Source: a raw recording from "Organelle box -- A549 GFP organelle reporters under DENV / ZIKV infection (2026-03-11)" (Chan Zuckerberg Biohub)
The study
Live A549 human lung adenocarcinoma cells, each well carrying one GFP-tagged organelle marker, were imaged in 3D every 6 h on a spinning-disk confocal, either uninfected (two wells) or infected with Dengue or Zika virus.

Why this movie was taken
It is one of 9 fields from the Dengue-infected LAMP1 well (C2), part of a systematic collection for comparing organelles across conditions; it was not chosen for any event. Left: GFP-tagged LAMP1, a lysosome marker, as a maximum projection that may not span the full cell depth, shown with gamma 0.7; the brightest parts can saturate. Right: label-free phase, one plane, reconstructed from brightfield. The scale is 0.353 µm per pixel. There are only 4 frames, at 0, 6, 12 and 18 h after the first; filming began a few hours after virus was added, at an unstated dose. No channel reports which cells are infected. Cells can move, divide or detach unseen between frames. Bleaching, drift and focus are uncorrected. Contrast is fixed across the LAMP1 movies; fields of one well may overlap and are not independent replicates.

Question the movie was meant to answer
Do the LAMP1 signal, its distribution, and the shape or number of cells change over 18 h in a Dengue-infected well, and does any change differ from that in uninfected or Zika-infected wells?

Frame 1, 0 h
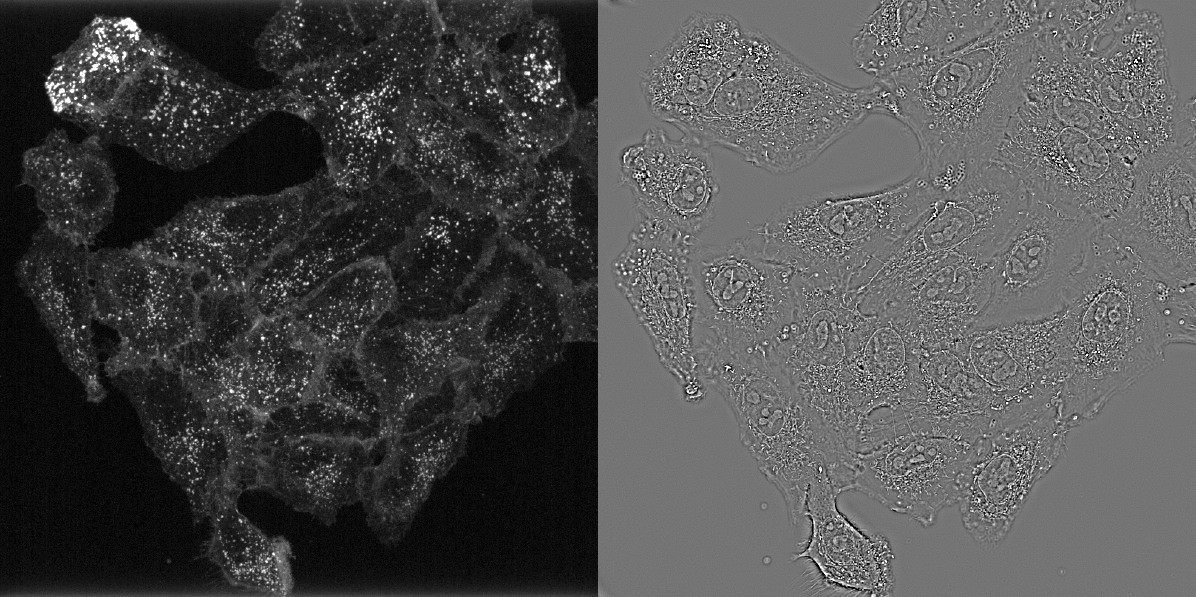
These A549 lung epithelial cells digest what they take in and their own worn parts in lysosomes, whose membranes are lined by LAMP1, a heavily glycosylated protein that helps keep the acid hydrolases contained. Motors carry lysosomes along microtubules, between the region around the nucleus and the periphery. Dengue meets this pathway early: in other work it enters by endocytosis and fuses mainly from late endosomes (PMC2951369), then replicates on remodelled ER while altering autophagy and lipid turnover (PMC3185800). The series asks whether the lysosome population or cell survival shifts as infection proceeds.

A few hours after virus addition, most cells form a spread, cohesive island with free edges, and phase shows intact oval nuclei with prominent nucleoli; two edge cells are more compact, one with retraction fibres, one with a cluster of small vesicles. In most cells LAMP1 marks many small, separate puncta scattered through the cytoplasm and sparse over nuclei, a normal-looking pool of lysosomes and late endosomes. Fainter LAMP1 along cell borders probably reflects the fraction at the plasma membrane. One cell at the island's edge carries much brighter, larger, crowded puncta, and a second, at another free edge, carries a milder version. Higher reporter expression or lysosome accumulation could explain them, and saturation exaggerates puncta size. Without an infection marker, neither can be called infected, and this frame is not a pre-infection baseline.

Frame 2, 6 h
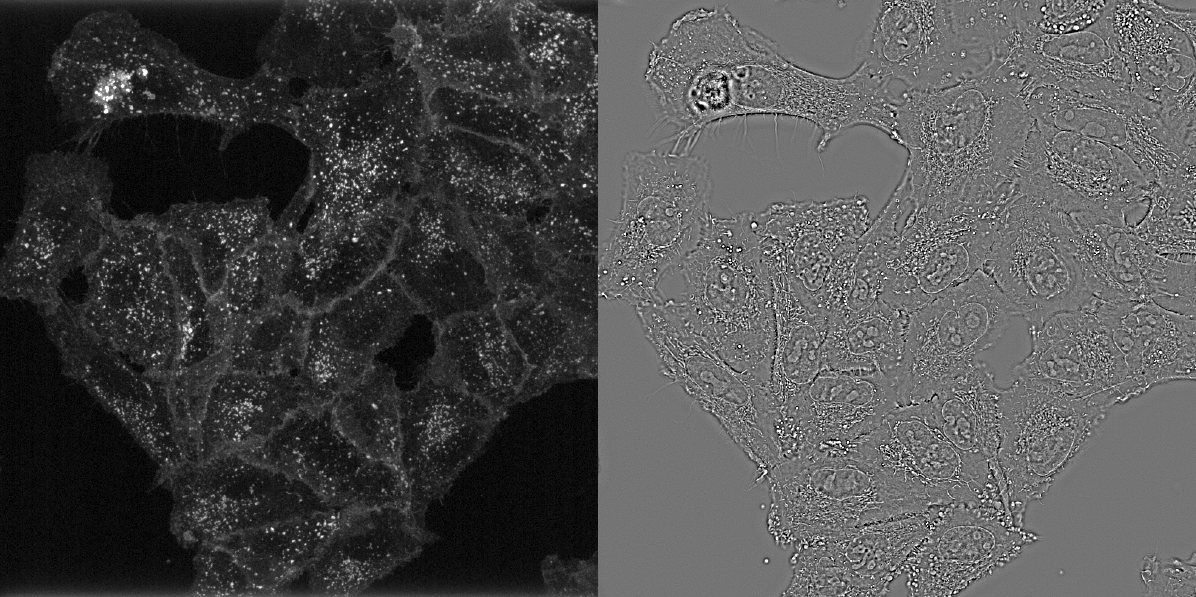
Most cells keep a dispersed lysosome pool while the island rearranges and spreads, but the LAMP1-bright edge cell has probably died. Its large puncta are gone from the periphery, leaving one compact, bright LAMP1 mass that coincides in phase with a round, dark-rimmed body about 15 µm across, pressed beside its neighbour's intact nucleus. A smaller LAMP1-positive body lies next to it, as fragmentation of a dying cell would leave. The neighbour now spreads across this corner, so it may have engulfed the remnant or simply lie beneath it; a single phase plane cannot decide. A shrinking or rounding live cell, or one that left, remains possible. One such event cannot be attributed to Dengue. The second, milder LAMP1-bright cell's area holds an intact nucleus and separate puncta, so bright lysosomes need not precede death.

The spread cell has also pulled back its margin along the gap, leaving thin retraction fibres, while the formerly compact cell opposite has flattened and a new opening has appeared within the island. Elsewhere, nuclei look intact and LAMP1 puncta stay small and separate, gathering near nuclei in some cells, with no shared collapse or swelling. Small round vesicles bead several free margins, and a compact cell at the field's edge is packed with them. Sharper border LAMP1 may reflect tighter contacts or focus.

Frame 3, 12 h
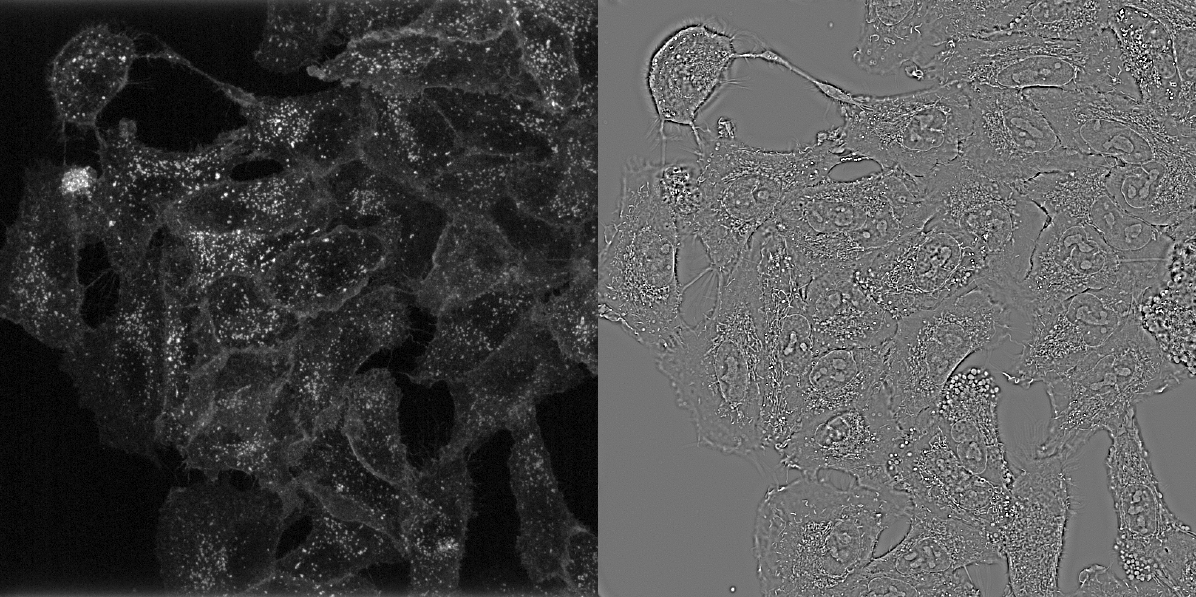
The island loosens and rearranges while most cells keep a lysosome pool of small, separate LAMP1 puncta, clustered beside the nucleus in several. The spread edge cell has probably retracted into a compact, phase-rimmed body still tethered to the island by a long thin process; its LAMP1 stays punctate, and migration, stress or pre-mitotic rounding could each explain it. A bright LAMP1 mass of similar size to the 6 h remnant now sits about 35 µm away, against two neighbours, over a granular body in phase. If it is the same remnant, stable engulfment by the spread cell becomes less likely.

Gaps have opened in the lower island as cells spread into formerly bare substrate, so covered area still grows. At least four cells now carry clusters of round, phase-visible vesicles, more conspicuous than the marginal beads at 6 h. They lack matching bright LAMP1, so vacuoles, lipid droplets or surface blebs fit better than swollen lysosomes. A large granular cell at the field's edge is packed with similar vesicles yet keeps ordinary LAMP1 puncta, so it need not be dying. Uninfected wells hold similar vesicle-packed cells, so these changes are not specific to Dengue; culture stress or ordinary motility could produce them.

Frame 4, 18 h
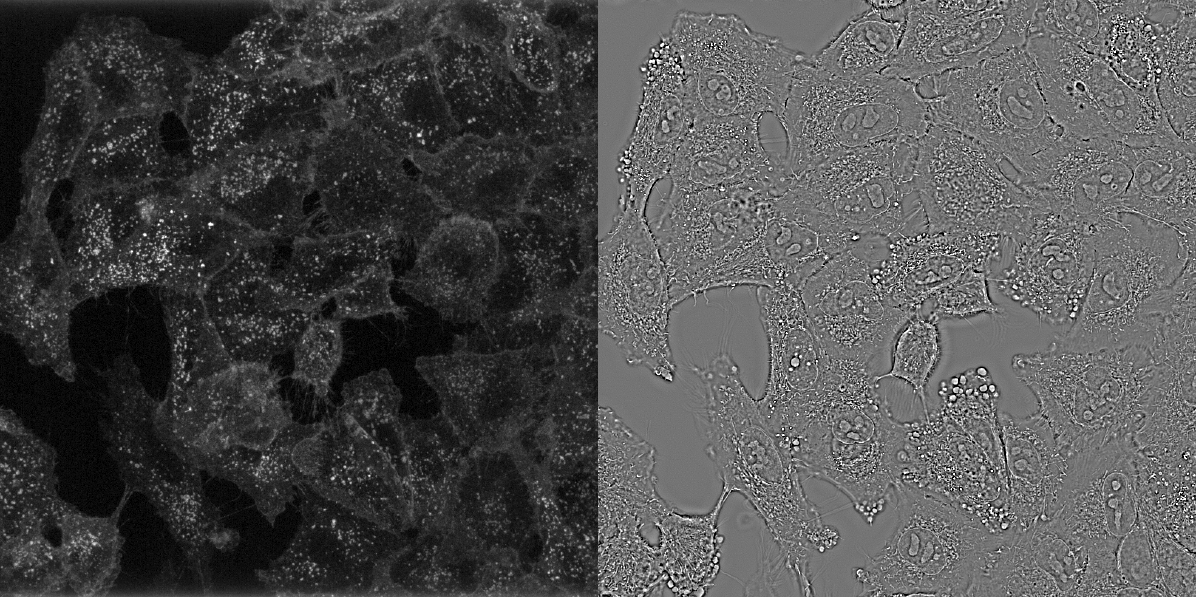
The island keeps tearing and resealing, with no sign of wholesale cell loss: cells cover about 86% of the field, up from 77% at 12 h. The rounded, tethered edge cell is gone, and spread cells with intact nuclei fill its corner. Respreading or division would fit, favouring reversible rounding over death, though it may have left unseen. A large gap has opened below it, and a compact cell held by short retraction fibres sits beside the central gap.

A dimmer, looser LAMP1 mass now lies among crowded puncta in a cell about 27 µm from the bright body's former position, over a small cluster of dark granules in phase. It may be the remnant being engulfed and digested, so uptake by this cell is again plausible, but identity across 6 h is unproven.

About eight cells, up from at least four, carry round phase-visible vesicles near their margins, still without matching bright LAMP1; the largest seem larger than before. The compact cell beside the gap and one flatter cell nearby show raised, even LAMP1, perhaps surface or dispersed protein; thickness could account for the first more easily than the second. Most cells retain small, separate lysosomes. Similar vesicle clusters in uninfected wells favour culture conditions or cell state over Dengue as their cause, without excluding a contribution from infection.

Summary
A549 cells digest endocytosed cargo and worn organelles in lysosomes, which LAMP1 lines and motors distribute along microtubules. Dengue is known from other work to enter through this endocytic route and later to alter autophagy, but no marker here identifies infected cells. From 0 to 18 h most cells kept small, separate LAMP1 puncta, clustered near the nucleus in some. One edge cell crowded with bright lysosomes at 0 h had probably died by 6 h, leaving a compact LAMP1-rich body. A similar body lay against neighbouring cells at 12 h, and a looser, dimmer mass lay among one cell's puncta at 18 h, so delayed engulfment is possible but untracked. The island rearranged throughout yet spread, covering about 69% of the field at 0 h and 86% at 18 h: gaps opened from 6 h, a tethered edge cell was rounded at 12 h, and spread cells occupied its corner at 18 h. Round vesicles without matching bright LAMP1, small and few at 0 h, beaded some margins at 6 h and became conspicuous at 12 and 18 h.

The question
The movie answers this partly. All four frames show a largely stable, punctate lysosome pool, with no shared swelling or collapse. The share of cell area occupied by bright puncta fell by about a quarter (without the bright edge cell), but by about 33 to 42% in three uninfected fields, 38% in a Zika field and 21% in a second Dengue field. The dimming is therefore not specific to Dengue; bleaching, focus, spreading or culture time could cause it. Covered area rose in all of these fields, so there is no sign of wholesale loss, though movement across the field edges prevents a meaningful survival count. Rounding, retraction, gaps and vesicle-packed cells also occur in uninfected fields, some from the first frame. No Dengue-specific change is apparent. A modest effect cannot be excluded: these are a few fields from single wells, with no infection label or pre-infection baseline.

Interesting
1. The LAMP1-rich remnant may be a dead cell taken up by neighbours, as airway epithelial cells can ingest apoptotic cells (PMC7448217). Death by 6 h is likely; uptake by 18 h is a low-confidence guess. Round, phase-dense bodies also appear in uninfected and Zika fields, so Dengue need not be the cause. Imaging every 5 to 10 min with a death dye, a membrane label in neighbours and z-stacks would distinguish engulfment from contact.

2. Vesicle clusters at cell margins increase here with moderate certainty, but are at least as prominent in uninfected fields, where one vesicle-covered cell still had an intact nucleus after 18 h. They could be surface blebs, non-lysosomal vacuoles or lipid droplets. In hepatocytes Dengue shrinks lipid droplets through autophagy (PMC3185800), so growing droplets would not match that known effect. Some large vesicles seem faintly outlined by LAMP1, which would suit blebs or vacuoles, but this could not be confirmed at this resolution. Neutral-lipid, membrane and fluid-uptake dyes, with viral-antigen staining in infected and mock wells, would test this.

3. A compact cell and one flatter cell show raised, even LAMP1 at 18 h. Lysosomes fusing with the plasma membrane could raise surface LAMP1, but cell thickness, high reporter expression or focus could look the same; confidence is low, and a vesicle-covered uninfected cell shows strong even LAMP1 too. Staining unpermeabilised cells for the LAMP1 lumenal domain, together with viral antigen and full z-stacks, would separate these.

